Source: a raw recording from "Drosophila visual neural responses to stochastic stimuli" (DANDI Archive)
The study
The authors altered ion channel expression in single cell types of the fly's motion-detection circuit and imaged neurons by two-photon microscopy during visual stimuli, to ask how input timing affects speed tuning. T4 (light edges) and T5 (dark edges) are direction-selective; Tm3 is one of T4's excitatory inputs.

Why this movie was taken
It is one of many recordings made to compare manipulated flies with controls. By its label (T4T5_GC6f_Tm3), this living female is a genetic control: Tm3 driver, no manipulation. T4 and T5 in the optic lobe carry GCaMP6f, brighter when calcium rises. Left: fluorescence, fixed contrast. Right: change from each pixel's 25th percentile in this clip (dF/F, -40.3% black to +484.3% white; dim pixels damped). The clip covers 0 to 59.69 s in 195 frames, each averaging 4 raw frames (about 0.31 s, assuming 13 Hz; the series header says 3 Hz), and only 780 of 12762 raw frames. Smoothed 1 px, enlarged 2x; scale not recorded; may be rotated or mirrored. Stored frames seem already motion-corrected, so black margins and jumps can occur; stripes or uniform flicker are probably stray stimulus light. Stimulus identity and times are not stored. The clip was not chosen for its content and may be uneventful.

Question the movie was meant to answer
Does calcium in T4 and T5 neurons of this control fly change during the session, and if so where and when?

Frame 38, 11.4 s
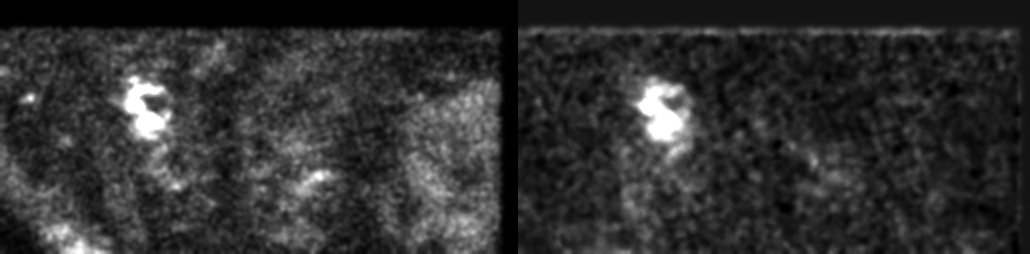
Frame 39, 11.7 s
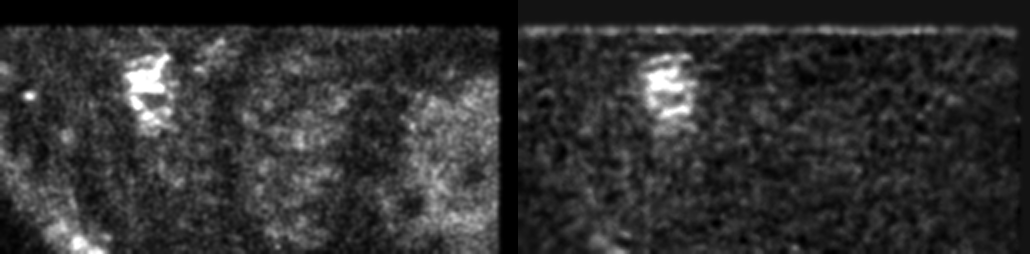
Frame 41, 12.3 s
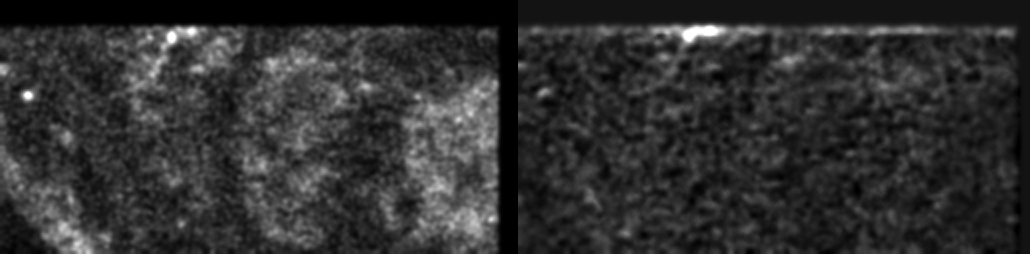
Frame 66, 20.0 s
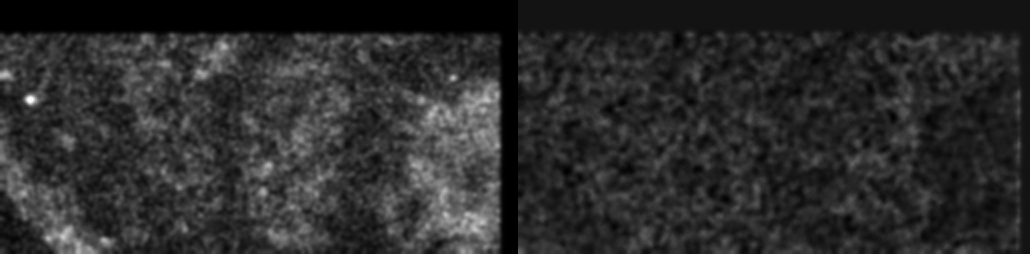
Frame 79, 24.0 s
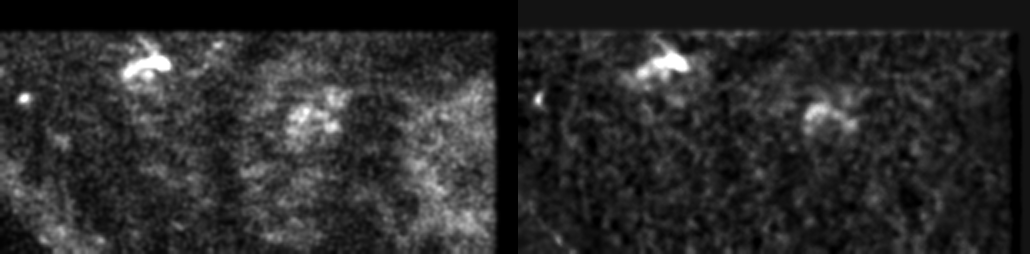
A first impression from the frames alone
Band and strips dissociate: the band end follows light polarity but not direction, the strips follow direction but not polarity. Seen: the band end brightens around 11.4-11.7, 34.8-35.4 and 59.4-59.7 s, covering both sweep directions, but not in the two falling-light sweeps. The strips do the reverse: each pair responds to both light and dark sweeps of one direction. Established: dendrites of all T4 direction subtypes share medulla layer 10, while T4 and T5 axons of one preference share a lobula plate layer. Inference: the band is layer 10 and the strips are lobula plate layers. Direction-independence adds to the light-only evidence in the notes. The band is then a place to measure T4 without T5 in this mixed line.

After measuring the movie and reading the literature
Input layer signals brightening; output layers signal direction
In the fly's motion-detecting cells, a band that is probably their input layer lit up in all three brightening sweeps and neither darkening sweep, while the output layers each mainly followed one sweep direction for both light and dark edges, as the known wiring predicts.

First, what could not be tested: there is no anatomical stack, no T4-only or T5-only imaging, and just one dark sweep per direction. The names of the layers are therefore inferred.

T4 cells gather inputs in the innermost medulla layer and report moving light edges; T5 cells gather theirs in the lobula and report dark edges. Both send terminals to four lobula plate layers, one per preferred direction. A line labelling all of them should show a light-only input band that answers every direction, and output layers that follow direction for either edge.

The main clip shows this. Stray light gives the order light A, dark A, light B, dark B, light A. The core of the band end responds in 3 of 3 light sweeps (143, 179, 169) and 0 of 2 dark ones (15, 13; quiet maximum 27). The four strips have direction indices of 0.5-0.7 and weaker polarity indices of -0.20 to 0.34, so "not polarity" is approximate. The dark edge did arrive: strip pixels peaking with the band answer it at about half their light response. Direction independence holds locally: 1069 of 2010 pixels pass in both light directions, and 4 of 55 blocks are strongly tuned. A middle stretch of the band has its own light-only peaks. Some measurements lean the other way: 105 and 138 band pixels pass in the dark sweeps, and the light B and dark B maps correlate at 0.53.

In other flies the result is looser. With the band outlined from average brightness alone, 3 of 4 testable flies respond in both light sweeps more than in either dark sweep; the fourth does not as a whole. All four show a small dark signal above quiet in at least one sweep. Three favour light B, and sideways movement of about 12 px during light sweeps weakens one of them, rec_15983099. The fair claim is light-dominated and responsive to both directions, not strictly dark-silent or untuned. One arm in a Mi1-manipulated fly does the reverse, as T5 dendrites should.

Averaging four frames could blur directions but not create a light preference; mixing of dendrites below resolution probably makes the band direction-blind. I put the medulla layer 10 explanation at 93%; indicator in other light-driven cells is the main untested rival.

It is not new. PMC10673857 imaged T4 in the medulla and T5 in the lobula because they are unambiguous there in a shared line; PMC5737883 recorded both from one line. The source paper could not be opened. This is a real, textbook result, useful as a check on recordings of this line.

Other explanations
1. Stray light or a brightness step: rejected, about 1%. Band peaks are brief, the background is a plateau, and they survive subtraction.
2. Motion or field-edge artefact: about 2% in the main fly. Shifts reach 4.3 enlarged pixels, and similar shifts in dark A (f78-79) give no band response. In rec_15983099 sideways shifts of about 12 px occur in light A and light B, against 4-9 px in the dark sweeps, so part of its left-edge signal could be tissue moving in or registration padding; the frames do show bright structures in the band.
3. Dark edge missed the band's field, or is simply weaker: about 3%. Matched strip pixels respond in the dark at about half light size; the core would then give 70-80, and gives 15.
4. Neighbouring patches each tuned to one direction and averaged: not supported in the main fly at this resolution (4 of 55 blocks strongly tuned), not excluded in rec_15982692 or rec_15982690. Single T4 dendrites are expected to be tuned but mixed below resolution.
5. Indicator in other light-driven cells, or Tm3 terminals: about 5%. Untested. Against: light-dominated fibres join band and strip, and two flies with the band carry Mi1 rather than Tm3 labels.
6. Averaging and excerpting: averaging 4 frames (0.31 s) and smoothing can blur directions together but cannot create a light-only response; the short excerpt (780 of 12762 frames) leaves single dark trials, so a missed dark response by chance is possible. The optical section mixes many dendrites, which can itself produce the direction-blind band.

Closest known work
Nearest: PMC10673857 (opened, passages). It imaged T4 dendrites in the medulla and T5 dendrites in the lobula, "locations where the cells can be unambiguously identified from a shared driver line"; T4 regions preferred light edges and T5 dark edges. Same as the practical conclusion here. Differs: jRGECO1a, expanding discs, no comparison with lobula plate layers in the passages read. Left as new: only a side-by-side illustration in these recordings.

PMC5737883 (opened, passages): medulla and lobula dendrites recorded together from one line of subtype c; those dendrites were direction-tuned because a single subtype was labelled.

PMC13096777 (opened, passages): overlapping dendrites of different T4 subtypes confound medulla imaging, which explains a direction-blind band in an all-subtype line.

PMC7069908 (opened, passages): review; T4 in medulla layer 10 light, T5 in lobula dark, one direction per lobula plate layer. Predicts the result.

PMC5582866 (opened, passages): same anatomy; direction selectivity about 0.8 per layer for light and dark edges.

PMC5047565 (opened, passages): four direction layers, diagonal motion; no medulla band in the passages read.

PMC13211874 (opened, passages): separates T4 from T5 by per-pixel contrast index.

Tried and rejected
- My first scoring windows missed the mid-band peaks, and I had read it as silent; corrected by a check.
- First other-fly ROIs were chosen partly from light-response maps; repeated with outlines from average brightness, which weakened dark silence and rec_15982690.
- Right-hand area of the main movie as T5 dendrites: 16 and 6 in light, 28 and 8 in dark, baseline SD about 5; not convincing.
- rec_15982702: no identifiable band.
- rec_15982324 upper-left stripes: 95, 67 in light, 9, 8 in dark; anatomy uncertain, not counted.
- Events outside the sweeps, such as rec_15982690 near f69, and the large second light peak of rec_15983099 near f122-124, when its strips are quiet: unexplained.

